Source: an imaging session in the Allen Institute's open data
# Stop, drink, run: visual cortex on its first day with new images

When a new picture appeared and this mouse reported it, the cells of its primary visual cortex that preferred the picture responded well. At the next flash of the same picture, less than a second later, they had lost about 40% of that response. This looks like ordinary fast adaptation, and part of it probably is. But four seconds later, with the picture still repeating, their average response climbed again, and the moment of its return depended on when the mouse finished drinking and ran again. When the mouse missed the change and got no water, the dip was much shallower and no rebound appeared.

Two histories therefore shaped these cells. Over a few seconds, they followed the animal's cycle of stopping, drinking and running. Over tens of seconds and longer, they carried a trace of which pictures had recently been seen.

## The circuit and the experiment

The cells are 177 excitatory neurons, 175 micrometres deep, in layer 2/3 of the primary visual cortex (V1) of one six-month-old female mouse. Such neurons combine input from layer 4 with local excitation, inhibition and signals about arousal, and send the result to higher visual areas. They carried the calcium indicator GCaMP6f and were imaged 31 times a second. The surrounding mesh of axons and dendrites, the neuropil, gave a second, pooled measure of local activity.

For an hour, a photograph flashed for 250 ms every 750 ms. After an unpredictable run of repeats it changed, and a prompt lick earned water. Licking too early postponed the change. A few flashes were omitted, and a short film ended the session. The mouse knew the task but had never seen these eight photographs.

It caught 156 of 164 changes in the first 45 minutes, then only 30 of 61 in the last 15, when it also ran much less. Its licks to repeated images, or false alarms, fell from 27% of eligible flashes in the first ten minutes to 8% in minutes 25 to 45. While engaged it was a fast runner: it met changes at about 50 cm/s, braked almost to a halt, drank for about four seconds and set off again.

## Each new image had its own small group of cells

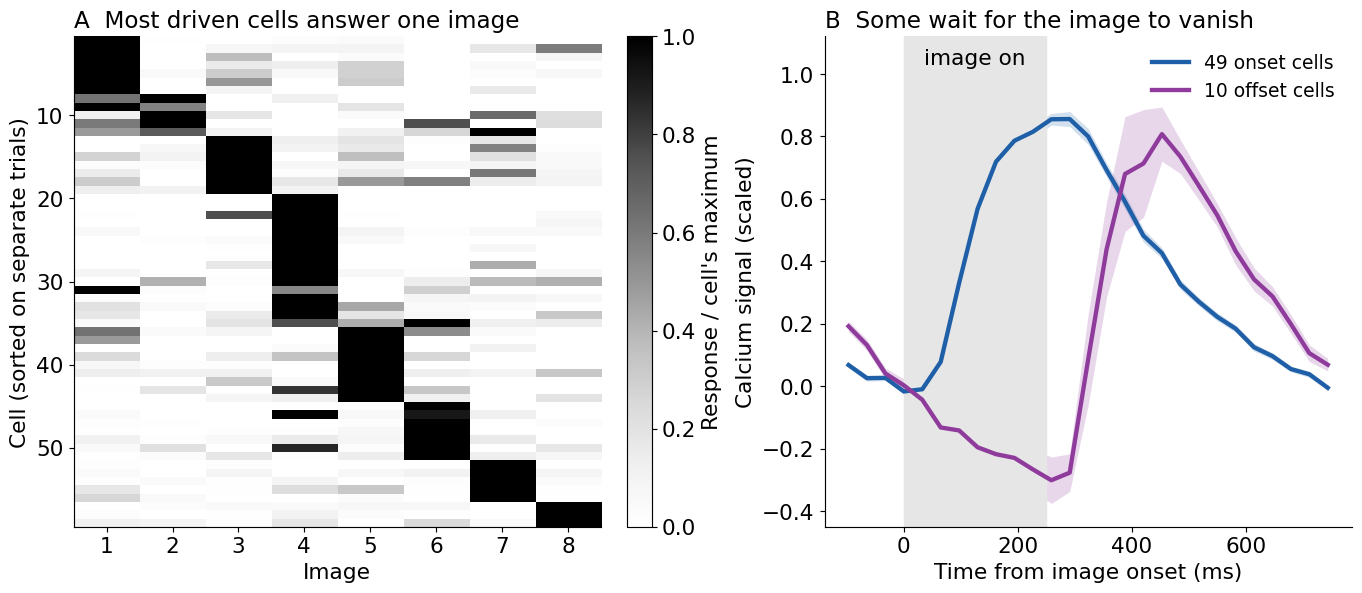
A third of the cells, 59, were clearly driven: they distinguished the images beyond chance and brightened by at least 2% to their favourite. That count depends on the bar, and 23 cells reached 5%. Each image was the favourite of 3 to 14 cells, and these groups were intermingled across the field.

The cells were already sharply selective on this first day. In 42 of the 59, no second image produced even half the best response. On trials not used to rank the images, the median cell gave 23% of its best response to its second choice and 7% to its third (panel A). Just 15 cells supplied half of all detected activity during the flashes. Even so, the population identified the image on 90% of single held-out flashes, where chance is one in eight.

Most driven cells, 49, rose while the image was on, reaching half their peak at about 120 ms. The other ten waited until about 350 ms, which is 100 ms after the image vanished (panel B). I call them offset cells, although with only one flash duration a very late onset response cannot be excluded.

The quiet majority were not all unresponsive. The film drove strong, repeatable responses in 24% of them and in 20% of the image-driven cells. The likely explanation is that each neuron needs a particular pattern in its own patch of the visual field, and eight photographs satisfy only a few.

From here on, a response of 1 means a driven cell's average response to its favourite image over the first ten flashes of a run, so weak and strong cells count equally.

## Responses dipped after reward

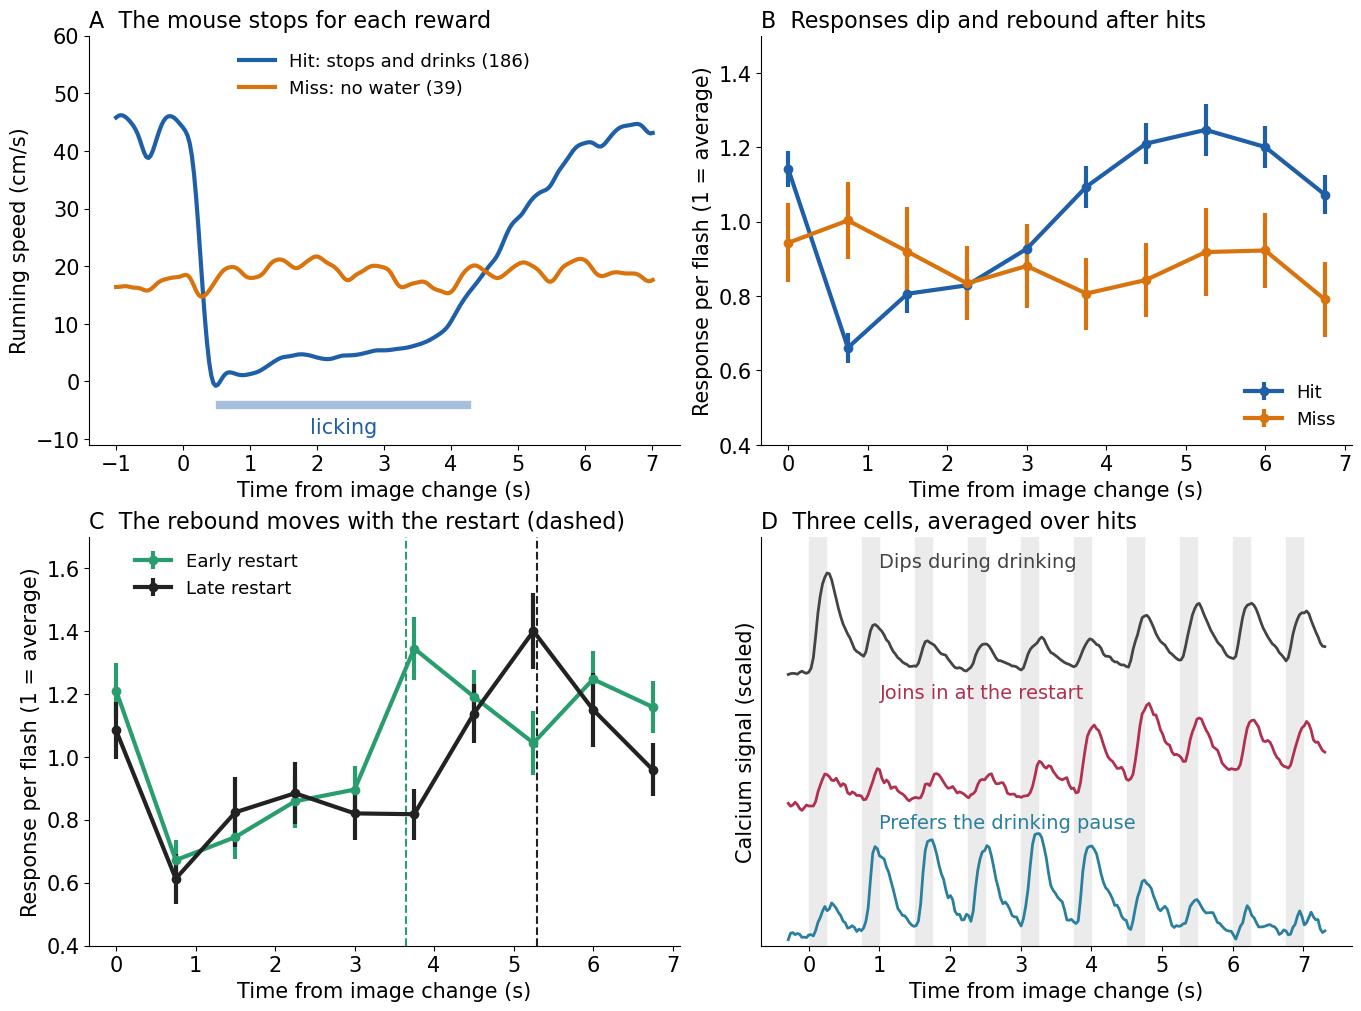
Across 186 hits, the driven cells gave 1.14 to the first flash of the new image and 0.66 to the second, a fall of 42% (95% interval 36 to 48%). Across 39 misses, with the same kind of visual sequence, they gave 0.94 and then 1.00 (panel B; error bars are standard errors). The fall after hits appeared for all eight images. Allowing for leftover neuropil light reduced it to about 30%.

A brief stop did not produce it. On 134 false alarms in which the mouse nearly stopped and licked briefly, without water, the response to the next flash was undiminished. By then, though, the mouse was usually moving again. The dip needed something more: the reward, sustained licking, a longer stop, or a freshly changed image combined with these.

Some fast adaptation does remain without reward. After misses, the neuropil response fell by 29% from the first flash to the second. The cells' fall ranged from nothing to about a third, depending on how the lingering glow of the previous flash is counted, but was always smaller than after hits. A measure that counts only large, abrupt calcium events fell by 33% in the driven cells, against 81% after hits. The large bursts evoked by a fresh image may thus fade on their own, with reward deepening the loss.

Most misses also came late in the session, and the mouse met them at an average of 18 cm/s, against 44 cm/s for hits (panel A). In the last 15 minutes alone, the difference in the dip between hits and misses kept its direction but was uncertain (p = 0.06).

Electrical recordings in other mice doing this task found that reward-related modulation in visual cortex is mostly suppressive, above all in V1, although it was concentrated in layer 4 and in probable inhibitory cells (Souza and colleagues, 2026, Frontiers in Behavioral Neuroscience). My guess is that drinking briefly withdraws the arousal-related drive that supports these cells. The pupil narrowed by about 4% during the pause, which fits, though it did so only after the dip had begun.

## Responses rebounded as the mouse set off again

After hits, the cells climbed from an average of 0.77 on flashes two to four to 1.22 on flashes seven to nine, a rise of 59% (interval 43 to 78%). After misses they stayed near 0.9. This difference held within the last 15 minutes, when hits and misses were equally common (p = 0.0002).

Weakly driven cells rebounded most. The rise was about 30% in the summed fluorescence of the driven cells, and only 10 to 20% in the strongest of them. Nor was the recovery complete by every measure: large calcium events regained only about 45% of their first-flash level.

The rebound kept the animal's time. In the third of trials with the earliest return to running, at about 3.6 s, the cells peaked on the flash at 3.75 s. In the slowest third, with a restart at about 5.3 s, they peaked on the flash at 5.25 s (panel C). Shuffling restart times among trials destroyed this match (p ≈ 0.001). The boost was greatest on the flash at or just before the restart. The end of licking predicted it equally well, so the two events cannot be separated.

Pupil size and gaze direction did not explain the rebound. The brain did shift at the restart, by less than a tenth of a cell's width, and adjusting for that shift halved the effect. But the shift is itself a marker of the restart. The neuropil, which should be insensitive to so small a movement, showed the same timing, and the driven cells stayed quiet when other images were showing. Movement of the tissue is therefore an unlikely main cause.

Other work offers a mechanism. Noradrenaline and acetylcholine axons in V1 become active just before a mouse starts to walk (Reimer and colleagues, 2016, Nature Communications). Locomotion also raises the gain of excitatory cells, apparently by relieving inhibition (Heintz and colleagues, 2022, Nature Communications). A burst of such input at the end of each drink would give this timing, though none of these inputs was recorded here.

## The cycle changed which cells responded

The cells did not all rise and fall together (panel D shows three examples). From the first flash to the drinking pause, 26 of the 59 weakened significantly and 8 strengthened. From the pause to renewed running, 16 strengthened and 3 weakened. A cell's preference for the pause or the run was consistent across separate halves of the trials (rank correlation 0.67).

Offset cells stood out. Their responses grew about threefold from the pause to renewed running, against 1.3-fold in onset cells (p = 0.005). Measured strictly in the period after the image vanished, their response still at least doubled, and it showed no such growth after misses. There were only ten of these cells, most of them weakly driven, and the result was unplanned, so it needs repeating.

At the other extreme, cells picked for a strong first-flash response rebounded little. On separate trials they fell by 44% after hits and recovered to only about 60% of their first response. The rebound of the average thus owes much to other cells joining in. The population still identified the image on at least 89% of flashes at every step of the cycle.

V1 is known to contain both cells that weaken and cells that strengthen during a sustained stimulus, depending on their balance of two kinds of inhibition (Heintz and colleagues, 2022). Such differences may decide which cells prefer each phase here. I would also guess that late responses depend more on recurrent cortical excitation than early ones, which would make offset cells especially sensitive to arousal.

## Images left a trace that outlasted their presentation

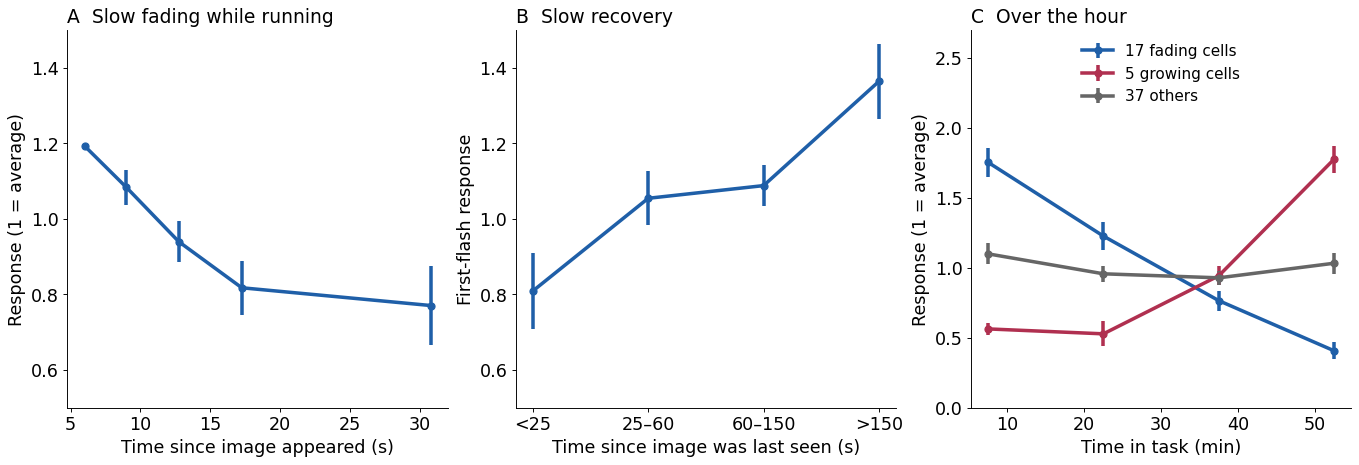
Once the mouse was running again, a slower decline appeared (panel A). In 57 long runs of one image, nearly all prolonged by false alarms, responses fell from 1.20 at about six seconds to 0.78 beyond 15 seconds, with a fall in 45 of the runs. Speed on these flashes stayed near 46 cm/s. Part of this is probably the rebound wearing off, but responses still fell by a quarter when the comparison began at about nine seconds. Gaze and pupil changes accounted for roughly a quarter of the decline.

The loss persisted while other pictures were showing (panel B). When an image returned within 25 seconds, its cells gave 0.81 to the first flash. After 25 to 150 seconds they gave about 1.07, and after longer absences 1.36. These values allow for the image, time in the session, running, pupil and trial outcome. Across 223 changes, absence and response had a rank correlation of 0.27 in the cells and 0.45 in the neuropil (both p < 0.001). The trend was positive in 43 of the 59 cells.

The weak response after short absences is the firm result. Continued recovery beyond 25 seconds was clear in the neuropil but marginal in the cells. The identity of the image immediately before the change had no detectable effect on the first-flash response.

The circuit thus registered that it had recently seen a picture, across 10 to 30 intervening flashes. Recency seems to have mattered to the mouse too. In the first 45 minutes it caught 28 of 34 images that returned within 25 seconds (82%), but 128 of the other 130 (98%; p = 0.001). The difference survived allowing for the image and the time since the previous change (p = 0.03), though it rests on only eight misses. It vanished in the last 15 minutes, when the mouse missed changes of every kind.

Slowly recovering synapses, or slow after-effects of firing in the cells themselves, could hold such a trace and make a returning picture look less new. Novelty may favour it: in passively viewing mice, long familiarity with a stimulus suppresses short-term adaptation in V1 (Chaloner and Cooke, 2022, Frontiers in Cellular Neuroscience).

## Over the hour, more cells faded than grew

The average response fell by a quarter between the first and third 15-minute periods, from 1.22 to 0.92, and then levelled off. The neuropil fell by a similar proportion. Over those 45 minutes running speed was steady and the pupil widened, so drowsiness is a poor explanation.

Across the full hour, 17 cells faded significantly and 5 grew, by two- to fourfold (panel C, where the groups are defined by these trends). Most of the growth came in the last 15 minutes, after the mouse had slowed. A readout trained on the first 15 minutes named 64% of images in the last 15, against 79% for one trained across the session.

Familiar images evoke less activity than novel ones in these neurons (Garrett and colleagues, 2020, eLife), and the decline may be the start of that process. This is the least secure finding, however. The tissue drifted sideways by about one cell width during the task. That was corrected, but any drift in depth could not be, and cells' trends were weakly related to changes in their resting brightness (correlation 0.28). With only hits from the first 45 minutes, just six fading cells and one growing cell remained significant. The shared decline is more believable than the fate of any one cell.

## The cells signalled changes but did not foretell false alarms

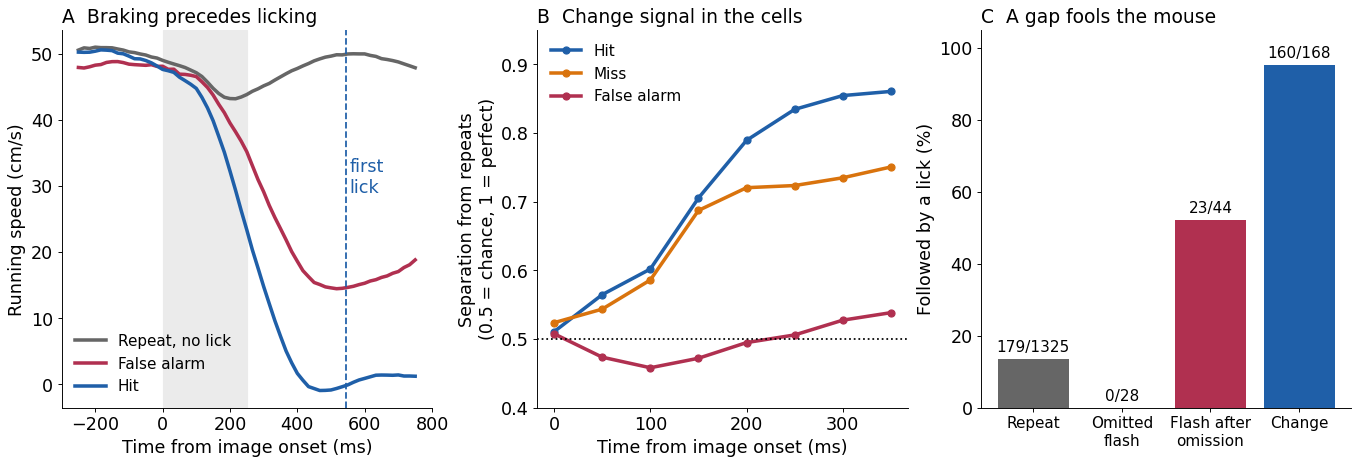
The mouse's legs revealed its decision well before its tongue did. On hits, running speed had halved by 233 ms after the change, whereas the first lick came at a median of 546 ms (panel A). Activity in the 300 ms before a lick therefore belongs to an animal that is already acting.

The cells' change signal arose about as early as the braking. On a scale where 0.5 is chance and 1 is perfect, they separated held-out changes from late repeats with a score of 0.70 by 150 ms and 0.82 by 250 ms. The signal was sparse: 2.7% of cells produced a detected calcium event at a change, against 1.2% at the flash before.

Missed changes still scored 0.72, against 0.83 for hits (panel B). Most were late lapses, and in the last 15 minutes the signal did not detectably distinguish hits from misses (0.50, on about 30 trials of each). The eight misses of the engaged mouse were different: their signal was weaker than on hits, and told the two apart with a score of 0.82 (p = 0.002). That gap opened only after 150 ms, as braking began, and was not significant in large calcium events. It could be either a cause or a consequence of the decision.

The signal's size did not predict reaction time. Before 165 false alarms the cells looked just as they did for any repeat (0.51, interval 0.46 to 0.56), even though the mouse was starting to brake. These errors may have arisen downstream, or in parts of V1 outside this small field.

One kind of false alarm did have a visual trigger (panel C, which covers the first 45 minutes and includes a few automatically rewarded changes). The mouse licked at none of 28 eligible omitted flashes, but at 23 of 44 flashes that followed an omission, against 14% of ordinary repeats. No cell was significantly excited by the omission itself, and the identity of the image was unreadable during it.

A published model explains such licks by depressed synapses recovering during the gap, so that the old image looks new (Hu and colleagues, 2021, PLoS Computational Biology). This session gives it partial support. After a gap the neuropil response was 22% larger, and the population looked slightly change-like (0.62). But the driven cells' response to their favourite image was unchanged, 0.81 before and 0.82 after, and the change signal was no larger on the occasions when the mouse licked.

## What this session suggests

These layer 2/3 cells reported which picture was present throughout the task. How strongly they responded, and which of them led, depended on how recently the picture had appeared and on where the mouse was in its cycle of drinking and running. In a skilled animal nearly every change is followed by a drink, so the two influences are easily confused. This mouse's misses and its variable restarts pulled them partly apart. The evidence is correlational and comes from one field in one animal, with no familiar images for comparison. If this reading is right, delaying the reward should delay the rebound and part of the dip, while leaving the slow trace of recent images in place.

